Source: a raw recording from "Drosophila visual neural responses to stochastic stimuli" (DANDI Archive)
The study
The authors alter ion channel expression in single cell types of the fly motion-detection circuit and ask how the timing of excitatory and inhibitory inputs relates to the speed tuning of the direction-selective T4 (light edges) and T5 (dark edges) neurons.

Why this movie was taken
It is one of many recordings made to compare manipulated and control flies. By its label this female is a genetic control, with a cac RNAi transgene but no target cell type. T4 and T5 in the optic lobe of the living fly carry GCaMP6f (brighter when calcium rises), imaged by two-photon microscopy at 930 nm. Left: fluorescence. Right: change from each pixel's 25th percentile in this clip (dF/F, -47.2% black to +433.8% white), so grey levels are relative to this clip. The session included random gratings, but the stimulus during this clip is not stored. The clip is the first 780 of 12762 raw frames, 4 averaged per frame, 0 to 59.69 s (13 Hz taken as the true rate; the series header says 3 Hz). Stored frames appear already motion-corrected: black margins, edge artefacts and jumps are possible, and 10 raw frames were moved back. Stripes or uniform flicker are probably stray stimulus light. No scale; orientation uncertain.

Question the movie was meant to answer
Does T4/T5 calcium fluorescence change during the session in this control fly, and if so where and when?

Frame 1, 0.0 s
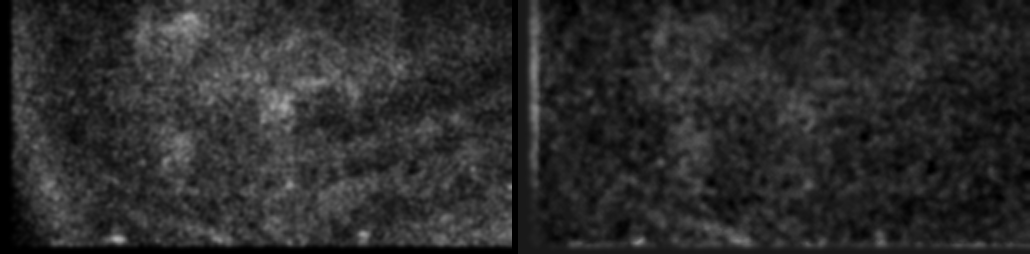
T4 and T5 are the fly's first strongly direction-selective neurons. T4 dendrites in the medulla read light edges and T5 dendrites in the lobula read dark edges. Both send axons to the lobula plate, where four layers each collect one preferred direction. Each cell compares excitatory and inhibitory inputs from neighbouring points in visual space, so a moving edge drives it well only if those inputs arrive in the right order and at the right delay. The study shifts such delays by altering channels in single input types. Here the RNAi against cac, the presynaptic calcium channel needed for transmitter release, has no target cell type, so the circuit should be essentially intact.

At the start the labelled neuropil looks mostly quiet. GCaMP6f gives a dim, diffuse signal with a few brighter patches and faint oblique bands, probably bundled or layered neurites, though the lobula plate layers cannot be assigned. Patches can reflect dense labelling as well as calcium. The dF/F is low and mottled, and the close-up shows only noise-scale texture. It is slightly raised over some bright patches, hinting at weak local activity that one frame cannot confirm; the bright border strip comes from motion correction. Grating-driven responses should appear as brief, repeatable rises in particular patches or layers.

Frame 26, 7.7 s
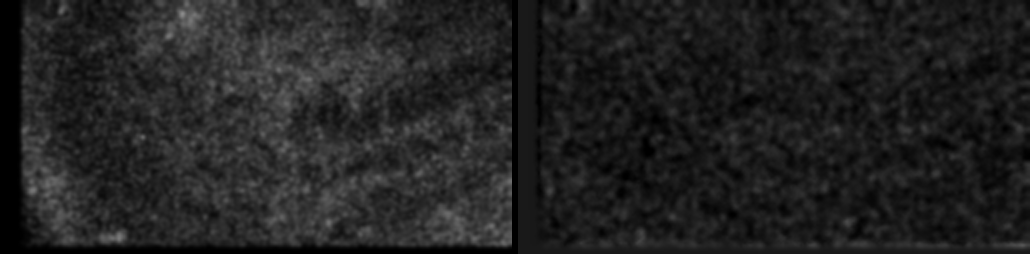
T4/T5 neurites in a few patches lose signal within about a second, then the labelled neuropil stays quiet. The central patch and the one deeper to its side have largely gone by 1.2 s, while the dark gap beside the central patch and the oblique bands remain. This strengthens the earlier hint of local activity: those patches were probably partly calcium, not just dense labelling. The speed fits GCaMP6f as calcium is cleared after a brief response, perhaps to the scan starting or to an unseen stimulus. Since we see only the end of the event, a shift in focus could also contribute.

The patch at the upper edge dims but persists, so dense labelling or resting fluorescence probably supplies much of its signal. The diffuse dF/F then drifts slightly lower without a new local rise, which could reflect calcium settling, early bleaching or slow tissue drift. No repeated, grating-like response appears, but without the stimulus record this quiet says nothing about tuning.

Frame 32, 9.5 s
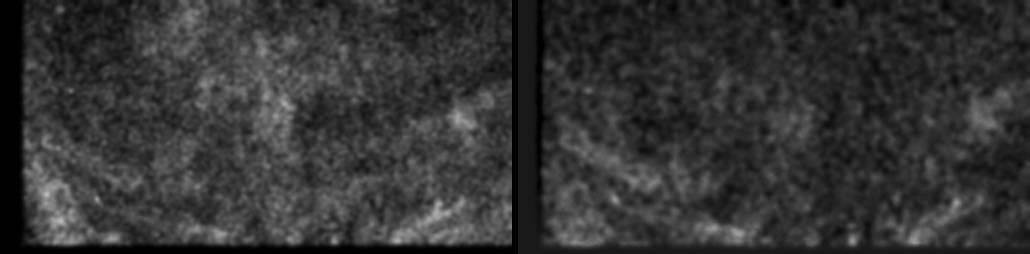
T4/T5 neurites now become active in sequence, the first clear rise in this clip. An oblique strand near one corner brightens from about 8.3 s and is strongest around 8.9 s. A compact patch on the same side follows, sharpest at 9.2 s. Between 8.9 and 9.5 s, a slanting band across the neuropil gains signal, along with spots between the two sides.

Each rise probably reports calcium entering depolarised neurites. The staggered onset would fit an edge or grating crossing successive receptive fields, or a changing direction recruiting different layers, but the stimulus is unknown. By 9.5 s the central patch beside the dark gap has also returned, which supports the earlier reading that part of its signal was calcium.

Under these local events the whole field brightens gradually from about 8 s, including its dimmest parts. That uniform share could be stray light from a brightening stimulus screen or widespread weak activity, whereas the different timings of the patches and strands call for local calcium. Tissue movement could still contribute, since the strands and dark gap change shape slightly and motion correction cannot undo focus shifts.

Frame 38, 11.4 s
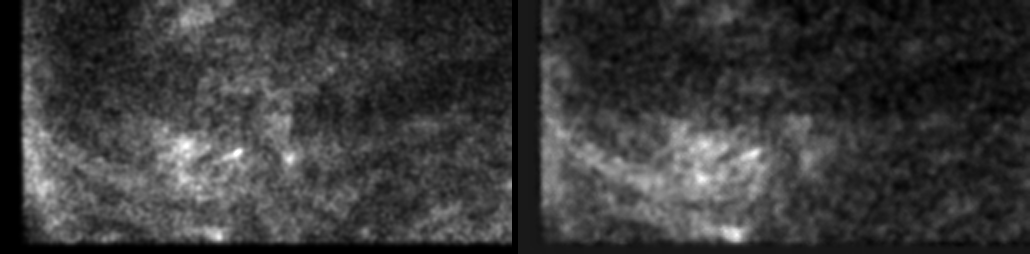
T4/T5 activity shifts across the neuropil instead of rising everywhere at once. The compact patch and corner strand that responded earlier have mostly faded by 10.2 s, while the slanting band on the other side strengthens. From 9.8 to 10.8 s the central patch brightens into a hooked shape, then weakens. Between it and the band, a new cluster lights up at 11.1 s and becomes the strongest signal by 11.4 s, with small bright foci that may be neurite swellings or terminals.

This hand-over supports the earlier idea that neighbouring groups of neurites take up calcium in turn, as a moving pattern could cause, though spontaneous activity or a changing stimulus remains possible. A spot seen only at 10.8 s is too brief to interpret.

Movement is now a stronger concern: motion correction leaves the upper third empty at 10.5 s, and similar partial gaps probably darken it at 10.2 and 11.4 s. That dimming is not a calcium fall, and focus shifts may alter the cluster.

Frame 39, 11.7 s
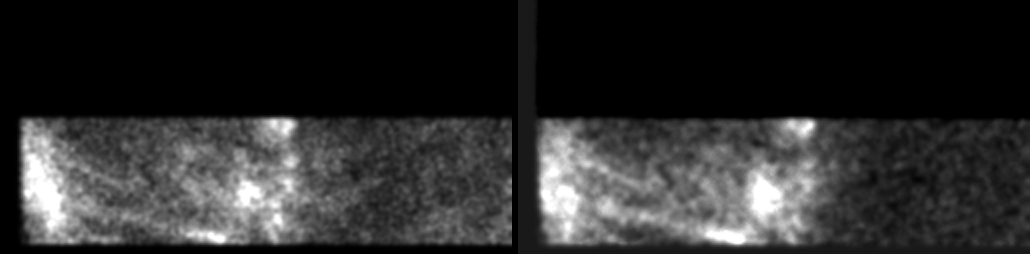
T4/T5 neurites now appear to hand activity on again, but tissue movement makes this the least secure step so far. The cluster of small foci that dominated at 11.4 s is lost, while a compact spot between it and the dark gap becomes very bright within one stored frame, above 400% dF/F. The neurites at the far margin and along the lower oblique strand also gain signal strongly, whereas those beyond the central patch stay dim.

A strong, patchy calcium rise could look like this, since GCaMP6f brightens quickly and neighbouring columns or layers can be driven at different times. The spot lies ahead of the 11.4 s cluster in the direction of the dark gap, so it may be the next step of activity moving across the map. However, motion correction leaves nearly the upper half empty, so the brain probably jumped or the alignment failed. The dF/F may then compare different neurites with the earlier baseline. The bright spot along the lower edge and the border of the central patch still roughly match, which argues against complete misalignment, but not against a focus shift. Return of activity at the same spot in well-aligned frames would support calcium.

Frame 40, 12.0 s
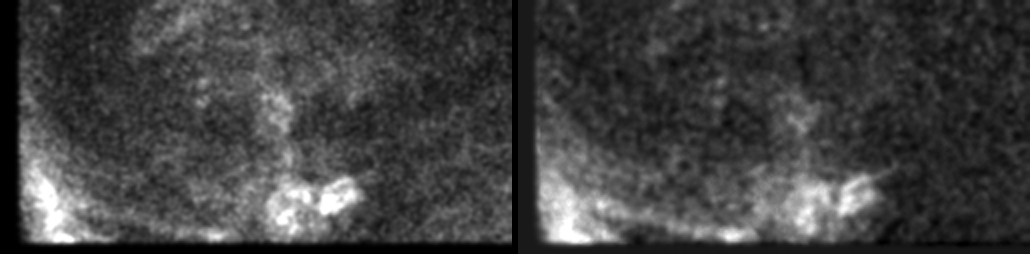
T4/T5 calcium signal is now concentrated in two adjoining compact clusters between the central patch and the lower edge, while the upper neuropil stays near its resting level. Each cluster holds small bright foci, perhaps swellings or terminals of neighbouring neurites. Their rise within one stored frame is fast enough for GCaMP6f.

The clusters lie farther toward the outer side than the bright spot of 11.7 s, just as that spot lay beyond the 11.4 s cluster. Three groups in a row along one path fit neighbouring columns being recruited one after another, as by a moving edge, and a travelling response would not be expected to linger at the 11.7 s spot. Its nearly complete loss in about 0.3 s is still fast for GCaMP6f decay after a strong rise, and the field was incomplete then, so misalignment or a focus shift may explain part of that step.

The far-margin neurites and lower oblique strand stay bright across both frames, making them the more secure sign of sustained calcium, while the central patch is only faintly raised.

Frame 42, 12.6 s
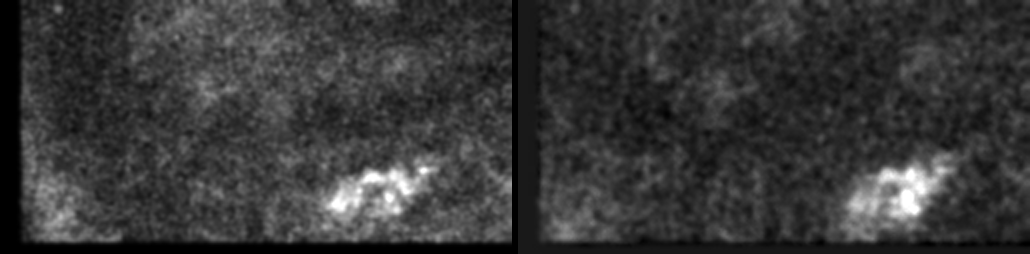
T4/T5 activity narrows to one region and then shifts away from the central patch. By 12.3 s the nearer of the two clusters has largely faded, while the farther one becomes a compact, very bright spot. By 12.6 s an oblique chain of small foci replaces it, reaching farther out. This continues the outward path of the preceding second. A moving pattern recruiting neighbouring columns in turn could produce this one-way shift, with the foci perhaps being neurite swellings or terminals, but the stimulus is unknown.

The field stays filled, and a small spot near the upper corner holds its place, so gross sideways misalignment is less likely than at 11.7 s. The trailing neurites lose about half their signal per stored frame, which is fast but within reach of GCaMP6f (calcium dissociation 1 to 5 per second at 20 °C, PMC5138832). A focus shift or local tissue movement may still contribute.

The far-margin neurites and lower oblique strand fade over the same 0.6 s, so my earlier reading of sustained calcium there was too strong; a brief response clearing fits better. The central patch also returns to near its resting level.

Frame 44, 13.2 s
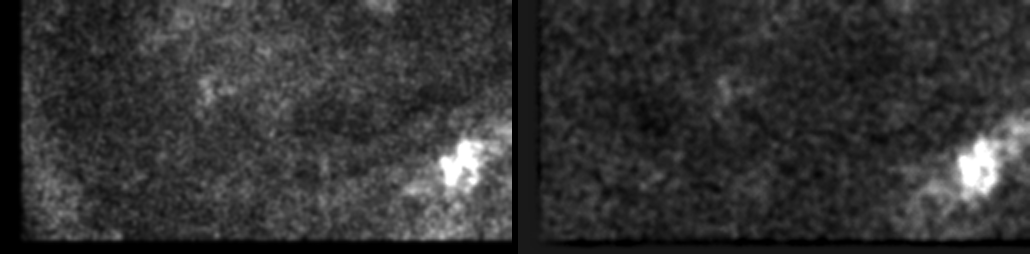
T4/T5 activity keeps travelling one way along the oblique strip, away from the central patch. At 12.9 s the inner foci of the chain have largely faded while its outer part lengthens. By 13.2 s the response has gathered into a compact cluster farther out, at the top of the dF/F scale, with only a faint trail behind it. T4/T5 arbors are known to be retinotopic, so an edge or bar crossing neighbouring receptive fields would raise calcium in them in this order. The dim centre within the cluster may be an unlabelled process or less active neurites between swellings.

The central patch stays weak and in place, so sideways misalignment is unlikely to create the shift. However, the small upper-corner spot I used as a landmark at 12.6 s is now lost, which weakens that argument. A focal plane sliding through a tilted, active layer could also mimic travel. The neurites left behind fall from about 420% to 65% dF/F in 0.6 s, quick for GCaMP6f but possible once calcium entry stops. The far-margin neurites keep dimming.

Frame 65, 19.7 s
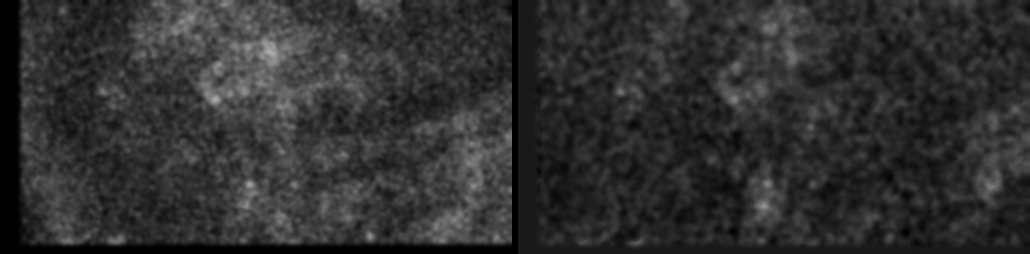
T4/T5 activity stops travelling and settles into a raised state held at several separate sites. The outer cluster at the side border loses about two thirds of its signal within 1 s, which GCaMP6f can follow as calcium is cleared, but it does not go out. It stays active with shifting foci and climbs again to about 240% dF/F near 19 s before weakening, so these neurites were probably driven repeatedly or held depolarised.

Neurites beside the central patch form a bright L-shaped group by 15.1 s. Those nearer the upper edge follow, strongest at 17.8 to 18.2 s and largely subsiding by 19.7 s. A small patch near the lower edge rises from 16.6 s to about 140% and is clearest at 19.1 to 19.4 s. It sits where the very bright spot flashed at 11.7 s, so that site now passes the test set then, although the extreme brightness of that frame may still be partly alignment.

The whole field also stays somewhat brighter than before 8 s, even in its dimmest parts. That uniform share could be stray light from a brighter screen, but the differing local time courses could not. Alignment shifts slightly at 18.5 s, so a brief curved strand near the lower edge is less secure.

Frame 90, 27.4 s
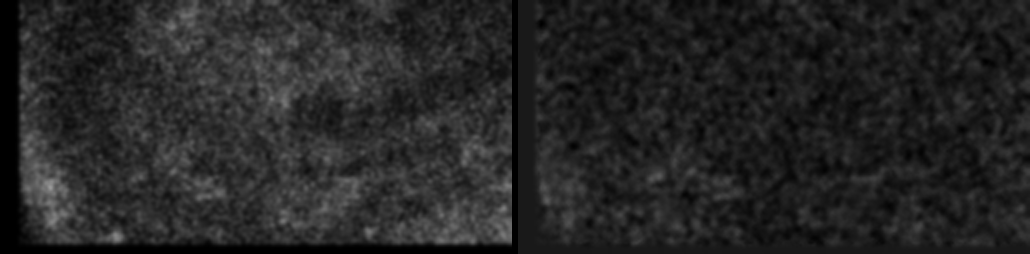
T4/T5 activity sweeps outward across the neuropil a second time, and then the raised state ends. Until about 22.5 s the side-border neurites stay active with shifting foci, upper-edge neurites brighten at 20.9 s, and the lower spot fades. At 22.8 to 23.1 s a small focus lights up inward of the far margin, at the place of the brief spot seen at 10.8 s. A two-part band follows at 23.4 s and moves toward the lower edge by 23.7 s. The neurites around the central patch brighten at 24.0 s, foci below the dark gap at 24.3 s, and the outer oblique strip at 24.9 to 25.5 s.

This is the path and order of 10.8 to 13.2 s, repeated about 12 s later and weaker. Retinotopic columns recruited in turn by a second edge or bar moving the same way would explain it. A landmark on the lower border is lost at times, so focus may contribute, but a chance shift is unlikely to repeat the whole order.

By 26.2 to 27.4 s dF/F is low almost everywhere, and even the dimmest parts of the field have darkened, so part of the plateau may have been stray screen light. The far lower corner stays bright with modest dF/F.

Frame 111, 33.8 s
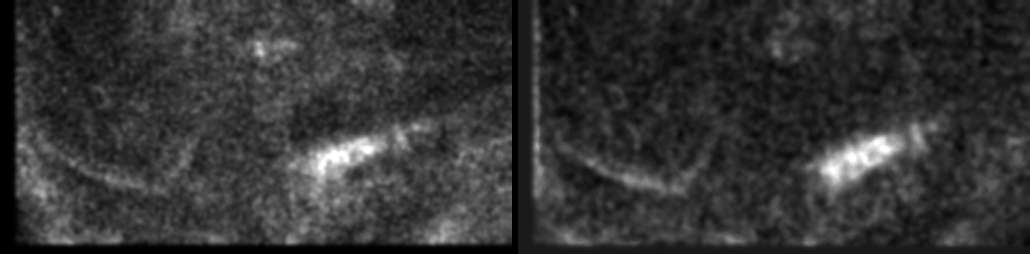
T4/T5 neurites stay quiet for about four more seconds, then a strong response sweeps inward from the side border. Through 31.7 s dF/F remains near baseline while the dark gap holds its place. At 32.6 s foci light up beside the side border, with the rest of the neuropil unchanged and the field still aligned. This local onset is good evidence of calcium entry, and argues against stray light as its cause.

The border foci become very bright at 32.9 s. The response then runs step by step along an oblique strip just below the dark gap: its outer end at 33.2 s, its middle at 33.5 s and its inner part at 33.8 s, as the border fades. The beaded foci may be swellings or terminals of neighbouring neurites. The direction is opposite to the two earlier sweeps, and the strip lies above the path they used. Since lobula plate layers each collect one preferred direction, a pattern now moving the other way would be expected to recruit a different layer, though I cannot assign the layers here.

A thin curved strand near the far lower corner and a small upper patch appear from 33.5 s. The strand follows the slanting band seen at 9.5 to 10.8 s, so it is probably a real bundle of neurites. Alignment shifts slightly here, so focus may also contribute.

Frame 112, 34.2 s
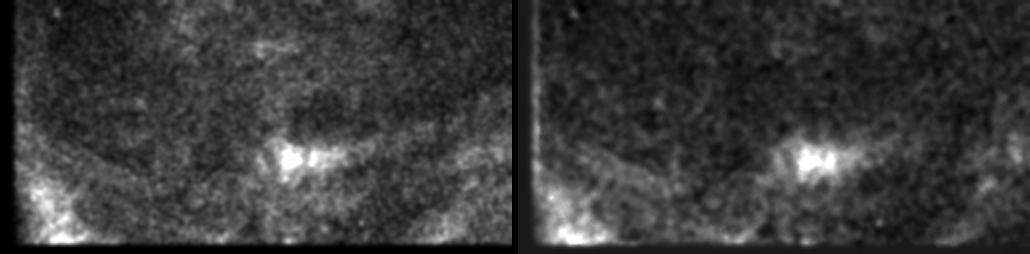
T4/T5 activity draws toward the inner end of the strip below the dark gap, while a second group of neurites becomes active in the far lower corner. The strip's outer foci, toward the side border, fade within one stored frame as its inner end concentrates into two very bright, adjoining foci at nearly 400% dF/F. This is one more step of the inward movement that began at the border about 1.5 s earlier. Neighbouring columns recruited in turn by a moving pattern could produce it, but the stimulus is unknown.

The far corner now rises steeply in dF/F as well as raw signal, from about 50% to 270%. Its earlier brightness still fits resting fluorescence, but calcium entry probably dominates here. Neurites along the side border also gain weakly.

The dark gap and small upper patch stay roughly in place, which argues against a large sideways jump. However, the thin curved strand blurs into a broader, dimmer band within 0.3 s. A small focus shift could do this, and could also reshape the strip and help brighten the corner.

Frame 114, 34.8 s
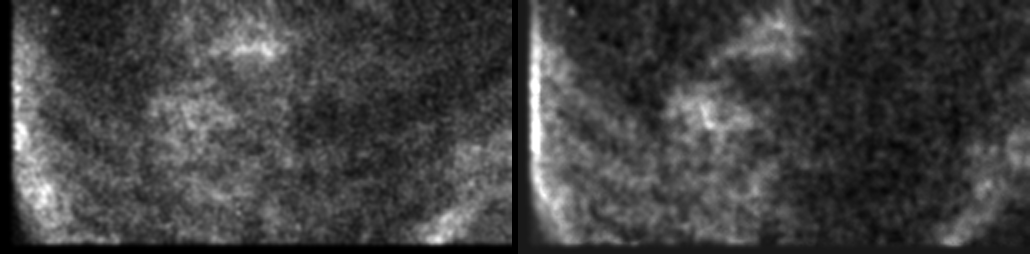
T4/T5 activity continues inward, leaving the strip below the dark gap and moving toward neurites on the side away from the side border. The two very bright foci weaken within one stored frame and give way to a broader group with a curved process. By 34.8 s this has mostly faded, and a weaker, patchy response lies still farther inward. With the outer-to-inner shift before it, this makes one-way travel more plausible, as if a pattern were recruiting successive retinotopic columns.

The small upper patch now gains dF/F as well as raw signal, so calcium probably adds to its resting fluorescence. The far-corner response loses its compact core and spreads along the adjacent margin, where the thin bright rim is a motion-correction edge effect. The lower oblique strand on the opposite side stays modestly active.

The opposed rises and falls argue against stray light. However, the dark gap blurs and the field edge shifts slightly, so a sliding focal plane could mimic some of the travel.

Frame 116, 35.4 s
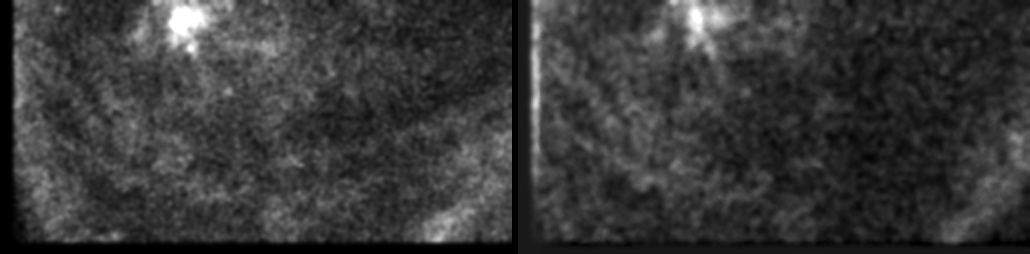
T4/T5 activity reaches the inner end of its path weakly, while the strongest signal appears in neurites at the upper edge. The inner response breaks into weak foci at 35.1 s, and by 35.4 s only a diffuse rise remains among the neurites inward of the far margin, peaking there at about 100% dF/F. The inward sequence therefore fades out near where the outward sweeps began. The far-corner neurites and adjoining margin also decline, a pace GCaMP6f can follow as calcium is cleared. The lower oblique strand stays modestly raised.

The upper-edge neurites go from dim to very bright in one stored frame, from about 25% to 310% dF/F, and rise a little further at 35.4 s, with a short process extending inward. The small upper patch beside them weakens. Their site is also brighter than its surroundings at rest, but so large a relative change is best explained by calcium entering another group of neurites, perhaps with receptive fields the pattern reaches later. Tissue settling after the slight shift at 34.8 s may add to it.

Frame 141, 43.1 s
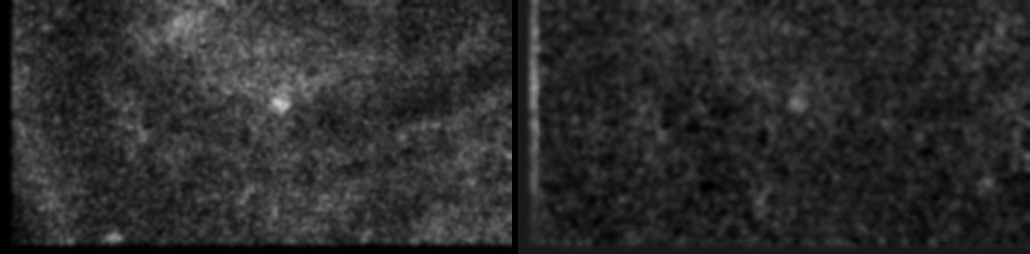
T4/T5 neurites wind down from their strong bout into a weak but lasting raised state, rather than to rest. At 36.6 s the upper-edge response is weaker and broken into foci reaching toward the central patch, while a separate small group in the lower neuropil peaks above 200% dF/F. By 37.8 s these responses and the lower oblique strand have largely faded. The upper-edge, central and lower groups nevertheless stay roughly 30 to 90% above baseline through 43.1 s, where they had been near zero in the quiet of 27 to 32 s.

The raised sites largely match those of 14 to 22 s: the L-shaped group beside the central patch, the upper edge and the lower spot, though the side border is now weaker. Activity held for seconds at the same places after each of two sweeps suggests these cells keep being driven, or stay depolarised, in one phase of a repeating stimulus. The whole field is brighter as well, including its dimmest parts, which may be stray light from a brighter screen and would add to the low dF/F.

The lower group brightens again at 40.6 s. A compact spot beside the dark gap is present at 41.8 and 43.1 s, with modest dF/F that suggests weak calcium entry or a labelled swelling coming into focus.

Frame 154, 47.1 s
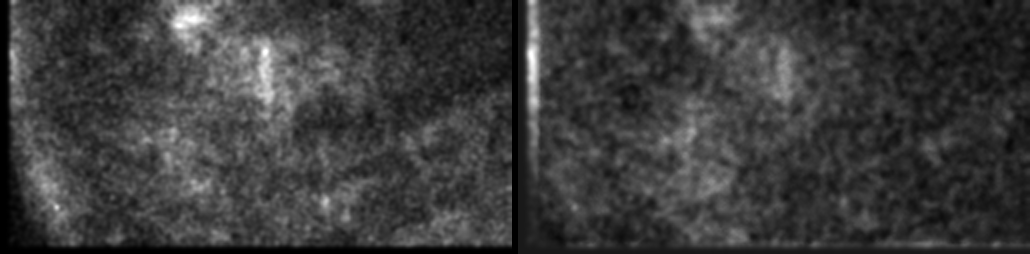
T4/T5 neurites become active again in a broad front that crosses the neuropil from the side border inward. Border neurites rise at 44.9 s, and the oblique strip below the dark gap and the neurites beneath it follow by 45.8 s. The neurites below the central patch peak at 46.5 s, as the outer strip fades. By 47.1 s a weaker, diffuse response lies farther inward.

This repeats the order and roughly two-second duration of the 32.6 to 34.8 s sequence, so one-way travel is now better supported. A pattern sweeping across retinotopic columns would fit, although the stimulus is unknown and a repeated tissue movement could mimic it. The dark gap stays recognisable throughout, arguing against a large sideways jump.

The upper-edge and central neurites brighten modestly at 44.3 s and again at 47.1 s, outside this order, perhaps through different receptive fields. The sharp central streak at 47.1 s has only moderate dF/F, so a labelled process coming into focus may contribute. The far corner brightens with little dF/F, so strong calcium entry there is unlikely.

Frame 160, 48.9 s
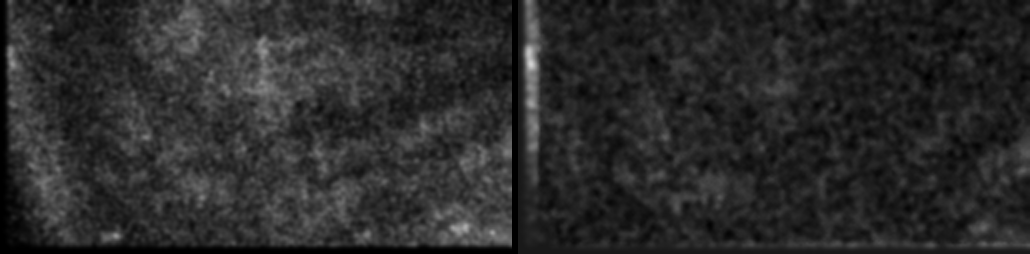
T4/T5 neurites let this bout die away gradually. The diffuse inner response fades where it was, with no clear successor farther inward, so the sweep ends here much as the earlier inward one did. Signal in the upper-edge neurites drops within the first 0.6 s, while neurites around the central patch briefly regain a hooked outline at 47.4 s and then dim. They are still clearly raised at 48.6 s, so the decline is slower than GCaMP6f would need to follow a single brief calcium rise; lingering activity may contribute. The whole field darkens over the same time, including its dimmest parts, which could be stray light falling as the screen dims. The dark gap and central streak stay in place, so a large tissue jump is unlikely.

The streak remains visible after much of its dF/F has fallen. This supports a labelled process with modest calcium on top, rather than one only briefly brought into focus.

Small foci at the lower end of the side border persist from 48.0 s, with a modest dF/F rise of about 60%. They may mark weak renewed activity or a slight focus shift.

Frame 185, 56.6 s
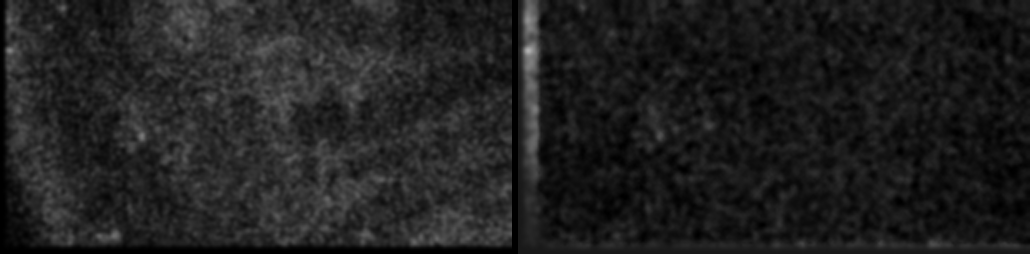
T4/T5 neurites enter the longest quiet stretch of the clip so far, with calcium near its resting level across most of the neuropil. The foci at the lower end of the side border largely fade by 50.2 s, so they did not start another bout. A small group farther up that border brightens at 51.4 s, is weaker at 52.9 s and gone by 54.2 s. This is probably a brief local calcium rise that GCaMP6f reports and then loses as calcium is cleared.

One weak response persists in neurites inward of the far margin. It is left over from the last sweep rather than newly started: it falls from about 95% dF/F at 47.4 s to 40 to 50% by 50 s, and is near 30% by 56 s, with a compact focus at 56.6 s. Weak continuing calcium entry or slow tissue drift could hold it up.

The central streak is largely lost by 51.4 s while the dark gap sharpens, so calcium or focus contributed more to it than I allowed. The field is slightly darker than in the quiet of 27 to 32 s, by about 8% in dF/F, which could be bleaching or drift. Without the stimulus record, the quiet cannot be tied to a blank screen.

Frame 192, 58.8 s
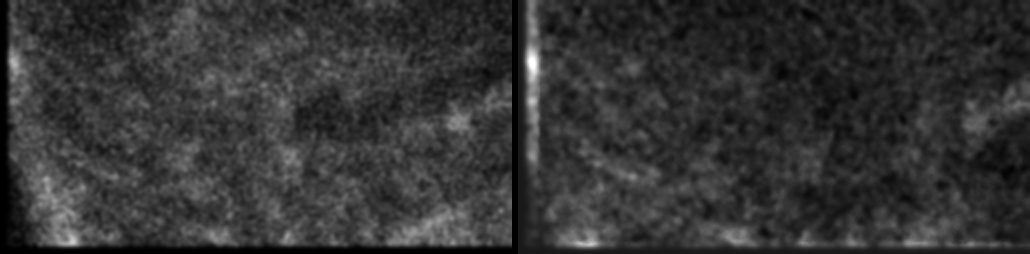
T4/T5 neurites end the long quiet stretch with a new bout, and it opens just as the first bout of the clip did. The lower oblique strand near the side-border corner rises at 57.2 s, and border neurites beyond the dark gap follow by 57.8 s. Their response sharpens into a compact focus at 58.2 to 58.5 s and weakens by 58.8 s, a time course that fits calcium entry and clearance. The far-corner neurites also rise at 58.5 to 58.8 s, though bright spots along the lower edge may be alignment effects.

The same strand, compact patch and slanting band came up in this order at 8.3 to 9.5 s, about 49 s earlier. Between the two lie an outward sweep at 10.8 to 13.2 s, its repeat about 12 s later, and two inward sweeps also about 12 s apart. Four events of about 12 s and a return to the start look like a repeating stimulus cycle. Other control flies recorded the same way have bouts at nearly the same times, which spontaneous activity or one fly's movement would not produce.

The thin curved strand reappears at 57.8 s and keeps raised dF/F for about 1 s. Because it returns at the same point in the cycle as the slanting band did, focus alone is a poor explanation.

